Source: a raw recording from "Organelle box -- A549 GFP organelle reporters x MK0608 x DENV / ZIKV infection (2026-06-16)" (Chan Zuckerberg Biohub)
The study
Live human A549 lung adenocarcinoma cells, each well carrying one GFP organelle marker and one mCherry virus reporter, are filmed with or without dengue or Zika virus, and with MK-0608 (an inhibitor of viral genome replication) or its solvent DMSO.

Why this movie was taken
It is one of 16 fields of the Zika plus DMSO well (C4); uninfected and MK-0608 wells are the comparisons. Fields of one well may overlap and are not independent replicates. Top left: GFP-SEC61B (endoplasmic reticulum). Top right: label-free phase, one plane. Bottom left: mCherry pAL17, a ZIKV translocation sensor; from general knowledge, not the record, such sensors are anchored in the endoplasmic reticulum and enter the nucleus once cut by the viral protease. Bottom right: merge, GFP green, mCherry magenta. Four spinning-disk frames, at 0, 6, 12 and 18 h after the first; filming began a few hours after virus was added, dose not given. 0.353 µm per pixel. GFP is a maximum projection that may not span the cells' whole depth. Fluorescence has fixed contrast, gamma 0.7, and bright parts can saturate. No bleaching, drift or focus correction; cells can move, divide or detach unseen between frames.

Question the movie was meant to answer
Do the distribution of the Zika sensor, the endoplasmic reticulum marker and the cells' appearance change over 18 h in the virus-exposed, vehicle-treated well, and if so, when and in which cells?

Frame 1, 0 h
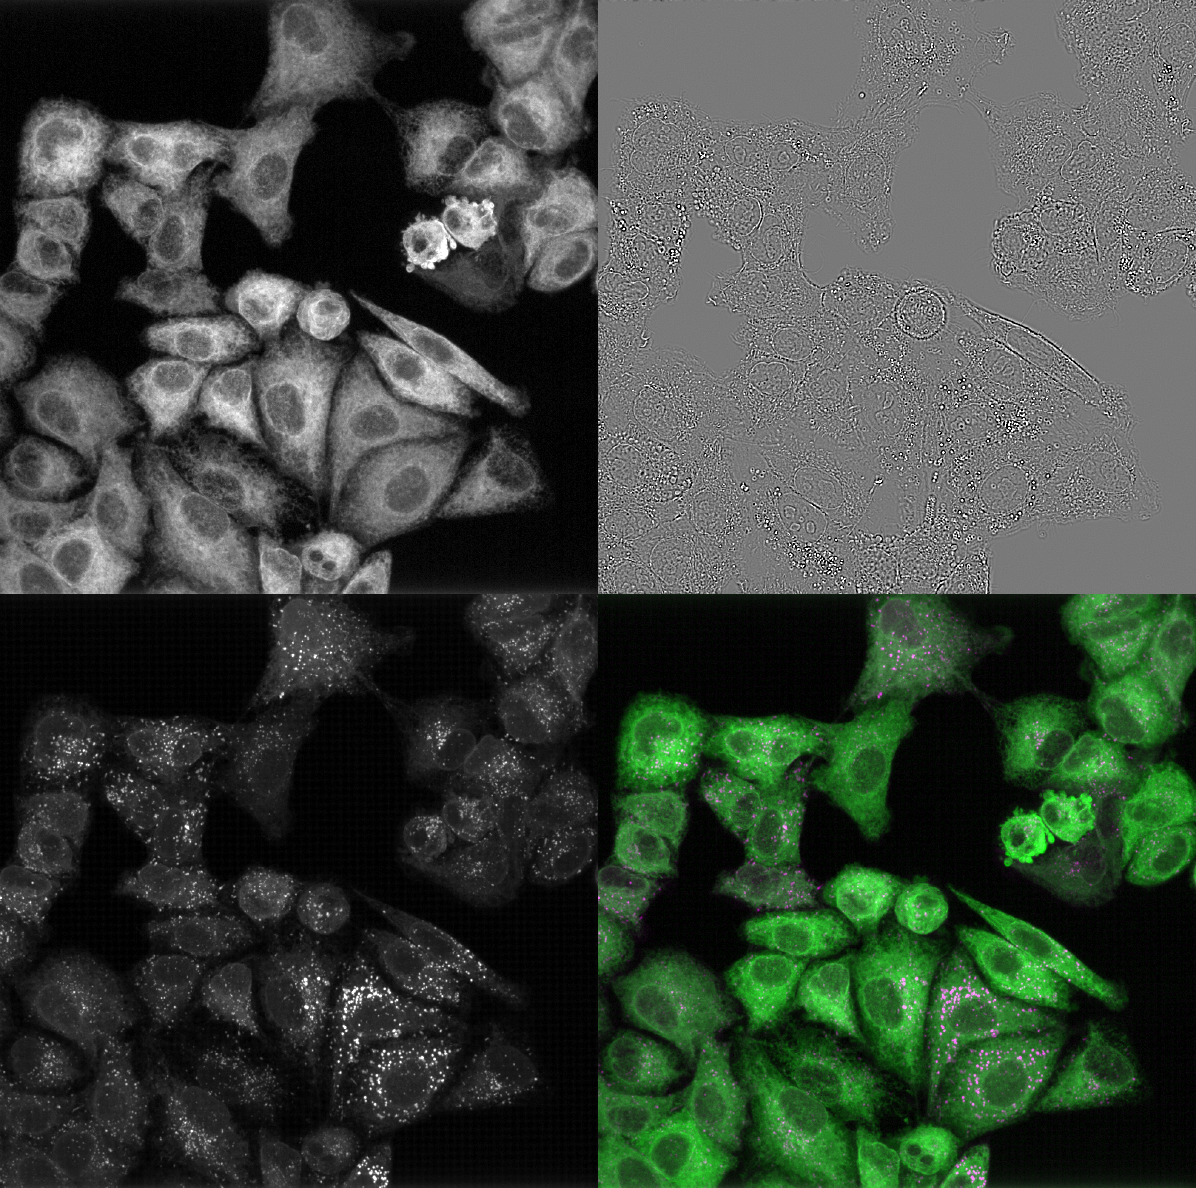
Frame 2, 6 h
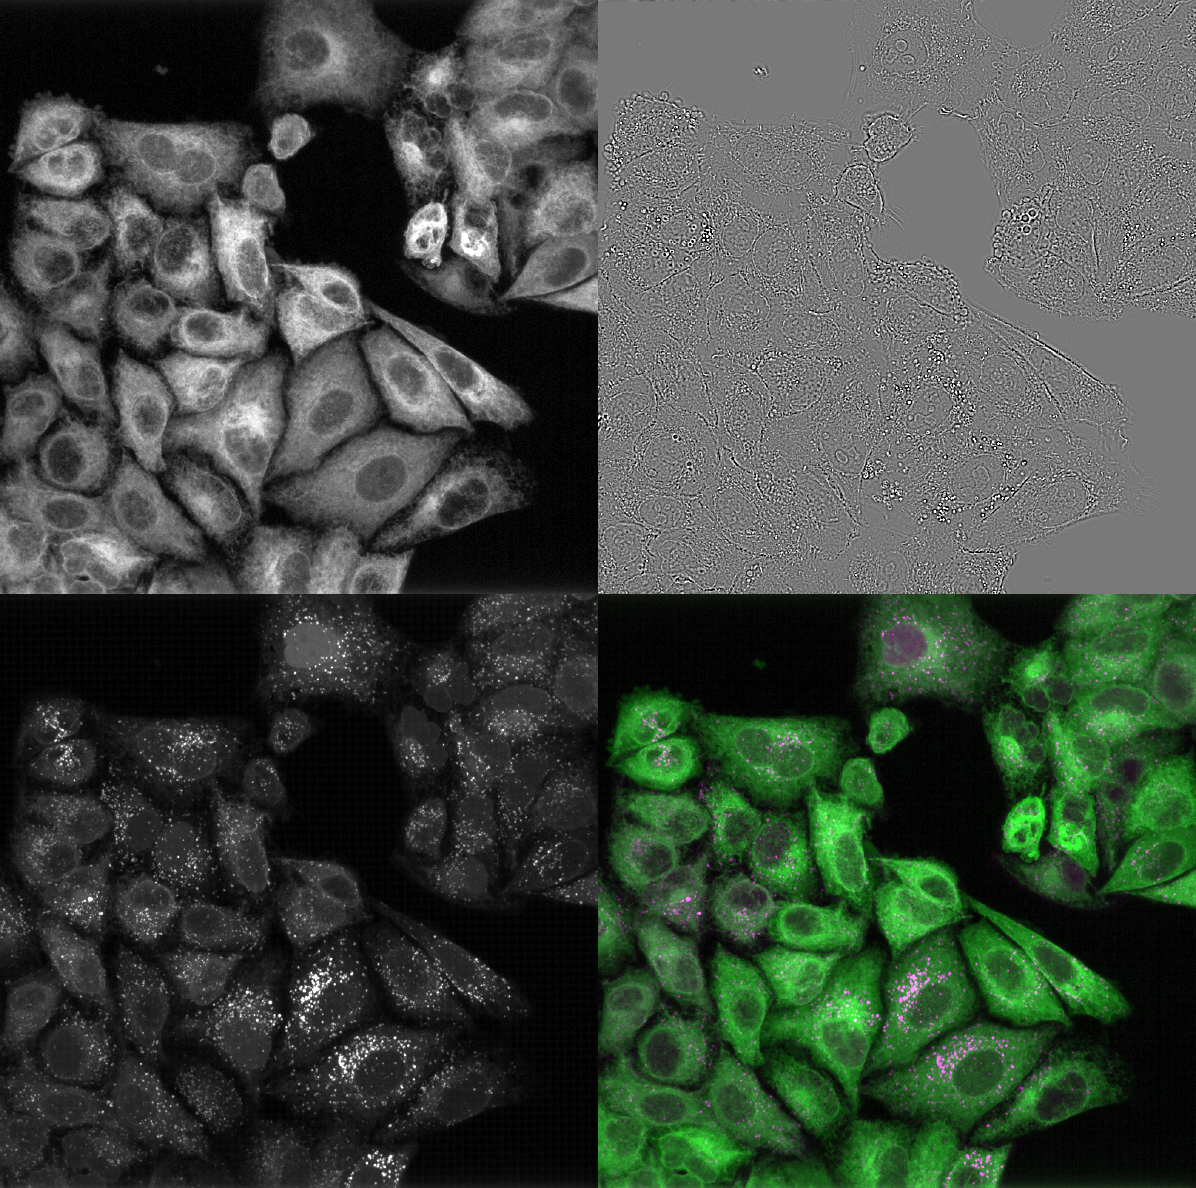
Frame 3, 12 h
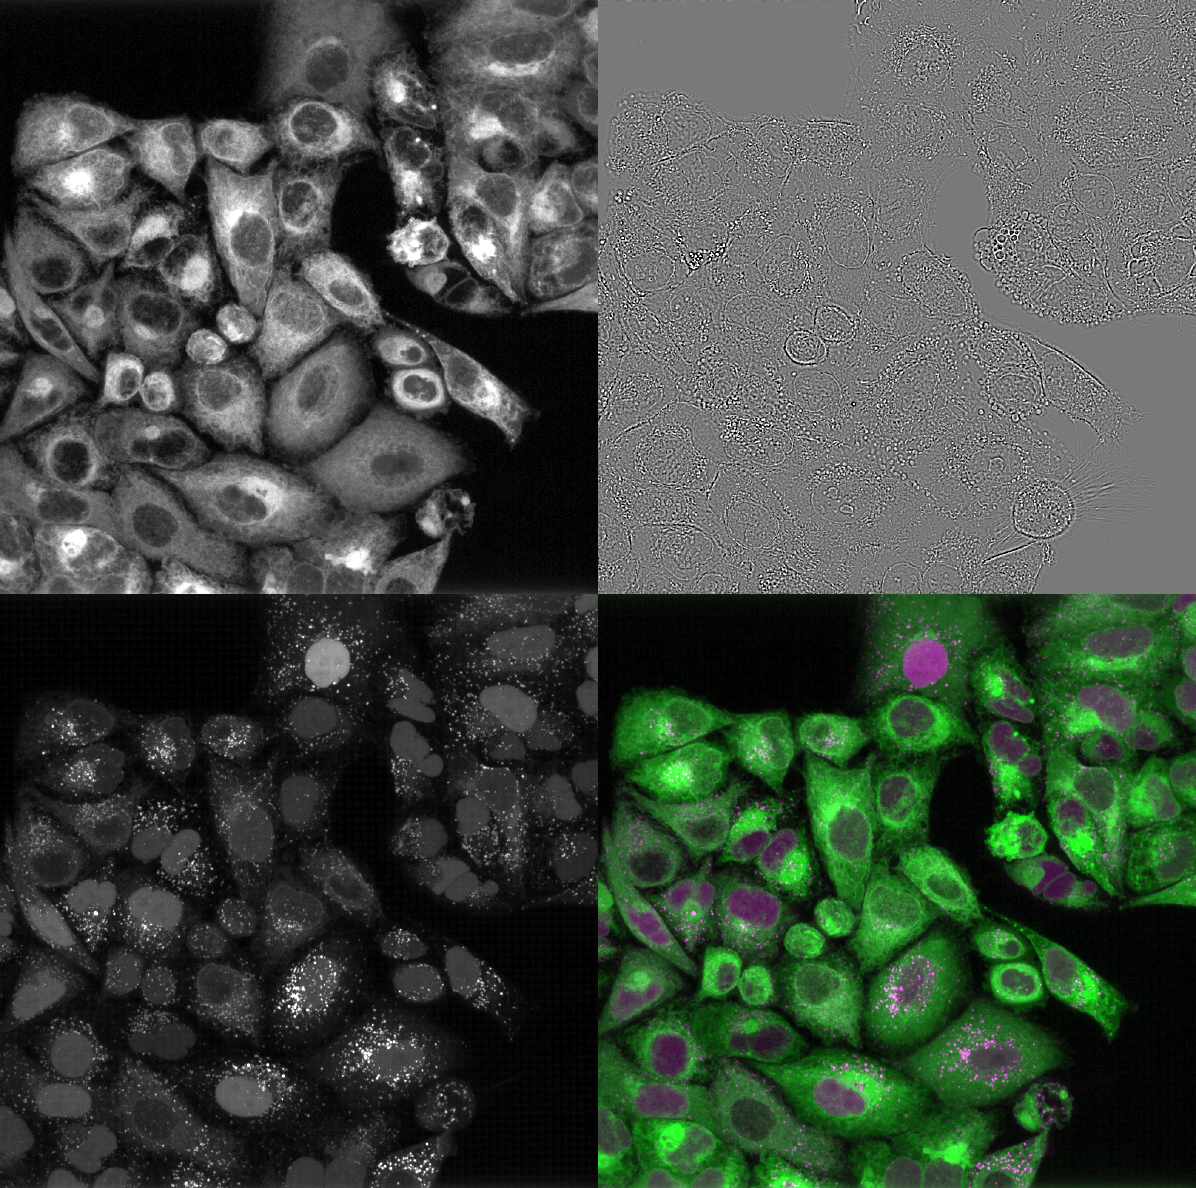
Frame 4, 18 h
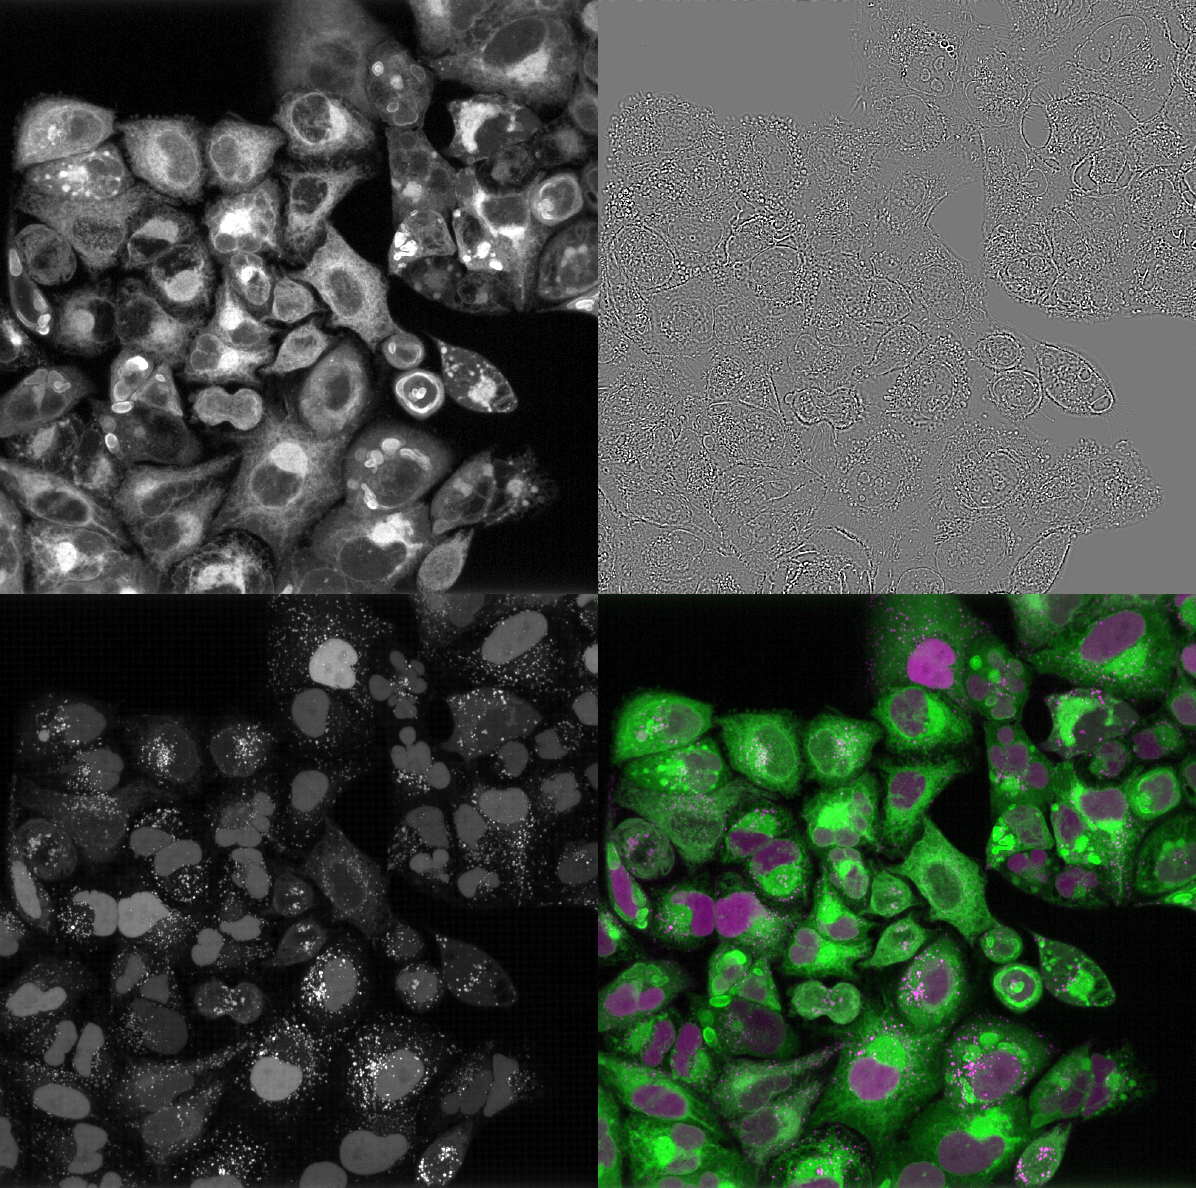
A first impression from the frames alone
A small cell's ER becomes a concentric shell with ring-like ER bodies inside it. At 12 h this small cell already has a thick bright ER shell. At 18 h it shows a sharp outer ring enclosing smaller bright ring-like bodies, and its close partner also contains an ER inclusion. The inner bodies lie where a nucleus would be expected, so they could be ER whorls beside or above the nucleus, or ER folded into a nuclear-envelope invagination. The pair was not present as two small cells at 6 h and may be daughters of one division, which would suggest a state inherited through mitosis. Membrane left from incomplete post-mitotic ER reassembly is another possibility.

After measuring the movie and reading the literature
Ring-shaped ER bodies appear late after Zika exposure
In a small rounded cell in a Zika-exposed well, bright ring-like bodies of ER membrane appeared over the nucleus between 12 and 18 hours of filming; about 19 cells in three fields of that well had comparable bodies, and none as bright was seen in two uninfected fields.

First, what cannot be tested: with projections every 6 h and no DNA, lamin, stress or viral-protein label, neither depth, layering, cause nor kinship can be settled. There is one well per condition.

Seen. At 12 h the small cell has a thick ER shell with inward knobs. At 18 h two or three bodies, together 3.9 um across and about four times brighter than the nuclear area around them, lie in its centre; the smaller is a ring. Its partner has one elongated ring.

The outer shell is ordinary: an uninfected rounded cell has nearly the same profile. The bright inner bodies are not matched in six uninfected rounded-cell measurements. Projection can place a body above or below the nucleus so that it looks internal; it does not easily make a ring four times brighter than its surroundings. Clipping affects the larger body only.

The bodies are not peculiar to this pair. By unblinded eye, about 9, 7 and 3 cells in three Zika fields have bright rimmed bodies at 18 h, none as bright in two uninfected fields; two cells in the MK-0608 field have faint ones. Against specificity, one uninfected field shows dim small loops and a dim ring in a nuclear shadow, and an automatic ring counter failed. Compact ER patches of all shapes rose 2.7- to 5.2-fold over the film in the Zika fields and ended at 23 and 33 uninfected; MK-0608 rose late to 53.

The target is probably infected: the sensor fills its nucleus at 12 h, unlike the cell there at 6 h.

The mitotic idea is weak. The pair may be sisters, but both exist at 12 h without rings, and one large neighbour, still a single cell, gains bodies in the same interval. That is one clear counterexample.

The sensor dips only 8% over the larger body, so above, below or in a dent all remain possible.

Inference: late Zika exposure is associated here with compact, sometimes whorl-like ER. The nearest known result is drug-induced GFP-SEC61B whorls of this shape and size (PMC8026990); Zika's perinuclear ER clustering is also known live (PMC10754076). What may be new is only the bright oval rings in a Zika-exposed well, and their appearance between two frames. I read passages, not whole papers, and the record has none. Z-stacks with lamin, EM, and PERK and dsRNA staining would decide.

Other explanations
1. Ordinary ER of a rounded cell in projection: very likely for the SHELL; an uninfected rounded cell (A4_3, 0 h) peaks at 0.59 round a dim centre with some inward ER, so the 12 h stage is near ordinary. About 10% for the inner bodies: in six uninfected rounded-cell measurements the 99th percentile within 12 px was 0.31-0.65 against 0.99 in the target, and no bright rings were seen. Six is few.
2. ER in a nuclear dent (about 35%; compatible with the main reading): knobs point inward at 12 h, and a dim ring lies in one uninfected nuclear shadow. Against: only an 8% sensor dip over the body, but mCherry may itself be projected.
3. State inherited through mitosis or failed ER reassembly (under 10%): sisterhood not shown; neither cell has rings at 12 h although both exist; one large neighbour that stayed a single cell gains several bodies between 12 and 18 h.
4. Replication compartment / convoluted membrane, not whorl (about 35%): known for Zika; dense perinuclear masses are common here.
5. ER in lysosomes (about 10-15%): puncta lie in the smaller ring, but across fields association is weak: 0.51 v null 0.41, 0.42 v 0.29, 0.42 v 0.30, above the 95% null range in two of three fields.
6. GFP-driven stacking alone: unlikely, as uninfected cells carry the same marker; may amplify.
7. Dying or rounding cell: not excluded for the target; rimmed bodies also occur in spread cells.

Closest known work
NEAREST: PMC8026990 (opened in passages): drug-induced ER stress makes oval ER rings up to 5 um, GFP-SEC61B-positive, multilamellar by EM. Same marker, shape and size; differs in cause (no Zika); its introduction cites whorls in herpes simplex infection and GFP-induced OSER. PMC10754076 (opened in passages): live ER imaging in Zika-infected HeLa cells; clusters merge into perinuclear replication compartments. Same virus and clustering; no oval rings in the passages read. PMC7708840 (opened in passages): SEC61B-GFP in fixed Zika-infected U87 cells at 48 h; dense crescent ER overlapping dsRNA; no whorl in passages read. PMC5915449 (opened in passages): EM of Zika factories and convoluted membranes. PMC9640912 (opened in passages): dengue protease sensor with ER marker; ER signal rises with translocation. Not opened: PMC8435300, PMC13517270, PMC2737311. What is left as new: bright oval SEC61B rings seen live in a Zika-exposed well, and their timing.

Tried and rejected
Results that went against or did not help: a basin-filling ring detector was not specific, marking ordinary reticular ER in uninfected fields (69 in A4_5 at 18 h against 48, 30, 20 in Zika fields) and only one hole in the target, so ring evidence rests on unblinded inspection. Uninfected field A4_3 has dim small rings. Patch counts at ratio 1.6 separated conditions less (199, 190, 175 v 133, 128 at 18 h; MK 144), at 2.5 more (91, 67, 34 v 12, 3; MK 7). At ratio 2.0 MK-0608 also rose to 53 at 18 h. Central mCherry level alone is not diagnostic: 36-67 in uninfected rounded cells. Puncta-body association was inside the null range in one of three fields. Summed GFP did not test sisterhood because neighbours were in the boxes. GFP-mCherry registration search gave no clear peak. A check printed nothing and was rerun as a check.

